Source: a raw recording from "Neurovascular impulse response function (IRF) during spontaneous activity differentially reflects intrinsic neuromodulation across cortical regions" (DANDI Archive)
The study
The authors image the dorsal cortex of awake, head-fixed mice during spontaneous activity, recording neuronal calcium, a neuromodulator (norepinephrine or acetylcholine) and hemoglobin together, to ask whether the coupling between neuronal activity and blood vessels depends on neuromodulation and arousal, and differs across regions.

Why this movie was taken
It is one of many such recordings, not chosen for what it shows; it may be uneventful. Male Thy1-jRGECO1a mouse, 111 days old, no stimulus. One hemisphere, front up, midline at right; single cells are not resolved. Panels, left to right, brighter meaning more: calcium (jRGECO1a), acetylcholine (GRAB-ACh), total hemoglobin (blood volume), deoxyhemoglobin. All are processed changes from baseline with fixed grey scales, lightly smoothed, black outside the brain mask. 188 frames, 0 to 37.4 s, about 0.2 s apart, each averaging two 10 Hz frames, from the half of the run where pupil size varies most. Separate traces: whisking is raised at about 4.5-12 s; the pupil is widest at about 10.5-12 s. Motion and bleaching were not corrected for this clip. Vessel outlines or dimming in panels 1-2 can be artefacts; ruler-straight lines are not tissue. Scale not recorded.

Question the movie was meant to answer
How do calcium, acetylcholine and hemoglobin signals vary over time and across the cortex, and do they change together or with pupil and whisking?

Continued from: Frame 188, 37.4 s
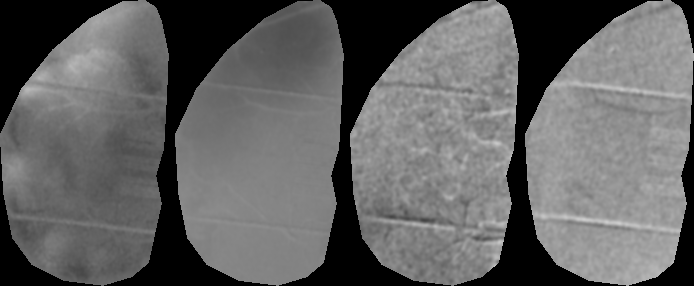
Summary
Cortical neurons consume oxygen, arterioles adjust blood delivery, and basal forebrain axons release acetylcholine as arousal changes. Before whisking, acetylcholine and blood volume drifted down. From 4.4 s, as whisking began, calcium rose posterolaterally and then across most of the hemisphere, with further waves at about 6.8, 8.2, 9.2 and 10.6 s. Acetylcholine turned upward in the same frame, reached a plateau from 8.4 to 10.6 s and outlasted the firing. From 8.6 s a network of surface arteries and the tissue around it filled with blood; this held through reversals of tissue displacement and closed from 11-12 s, about 1 s after the last broad wave, consistent with arterioles dilating and then narrowing. Acetylcholine then fell to a low around 30-32 s, interrupted by brief hemisphere-wide pulses starting at 19.4 and 32.4 s and followed by another at 36.0 s. Meanwhile neurons cycled between regional bursts and deep silences, probably up and down states. Local blood responses followed some of these bursts: posterolaterally at 13.4 s, laterally at 26-27 s, frontolaterally at 29.4 s, in posterior arteries at 33.4-34.0 s and probably centrally at 37 s.

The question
The movie answers this partly. Acetylcholine varied slowly and broadly: it rose with whisking, stayed high to the widest pupil and then fell, with short pulses in quiet periods, only some near slightly raised whisking. It followed hemisphere-wide calcium by roughly 0.6-1.2 s, a lag that sensor speed could produce. Calcium was faster and more regional: broad during whisking, later split between a frontal-lateral and a posterior group. Blood volume moved with both at the hemisphere scale, trailing calcium by about 1-2 s. Once the shared signal is removed, local blood volume followed local calcium by about 1 s and local deoxyhemoglobin fell at 1.2-1.6 s; this coupling was weak from 13 to 25 s (correlation about 0.3) and clearer from 25 s (about 0.55). The same 1.2 s lag appears in another run of this mouse and in a second mouse. Where blood went followed calcium, not acetylcholine, which was highest frontally during whisking while central and posterior cortex gained most blood. Deoxyhemoglobin ran roughly opposite to calcium and acetylcholine at slow timescales. So the signals share an arousal-like trend, with local neurovascular coupling on top. One bout, uncorrected motion (especially in the deoxyhemoglobin dips at 8.0 and 10.2 s), bleaching and absorption by blood prevent any claim that acetylcholine controls the coupling.

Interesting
1. Frontal acetylcholine swung most, at the top of the display range frontomedially near 10.6 s and lowest at about 30-32 s. Frontal cortex may receive more variable cholinergic input; uneven sensor expression or hemoglobin absorption could mimic this. Moderately sure of the pattern, unsure of its cause. Test with a ligand-insensitive GRAB-ACh control, absorption correction and axon calcium imaging.

2. In the quiet state acetylcholine still rose in pulses of about 9-12% dF/F, starting at 19.4, 32.4 and 36.0 s, each as calcium activity spread to posterior, posteromedial or central cortex; at 19.2-19.6 s activity clearly ran from front to back. Brief arousals may trigger both, or a travelling up state may recruit the basal forebrain. Sure of the pulses, less sure of the link. Test with face video at full rate, repeated-event averaging and optogenetic basal forebrain stimulation.

3. Frontolateral bursts at 27.8-28.8 s were followed by about 1 µM more blood and 0.6 µM less deoxyhemoglobin there than elsewhere, whereas the 20.6-20.8 s lateral burst drew only about 0.2 µM. Coupling strength may depend on region, burst duration or cholinergic state. Fairly sure of the frontolateral response, unsure why others are weaker. Test with motion-corrected arteriole diameters, and regional calcium-to-blood-volume fits sorted by acetylcholine level.

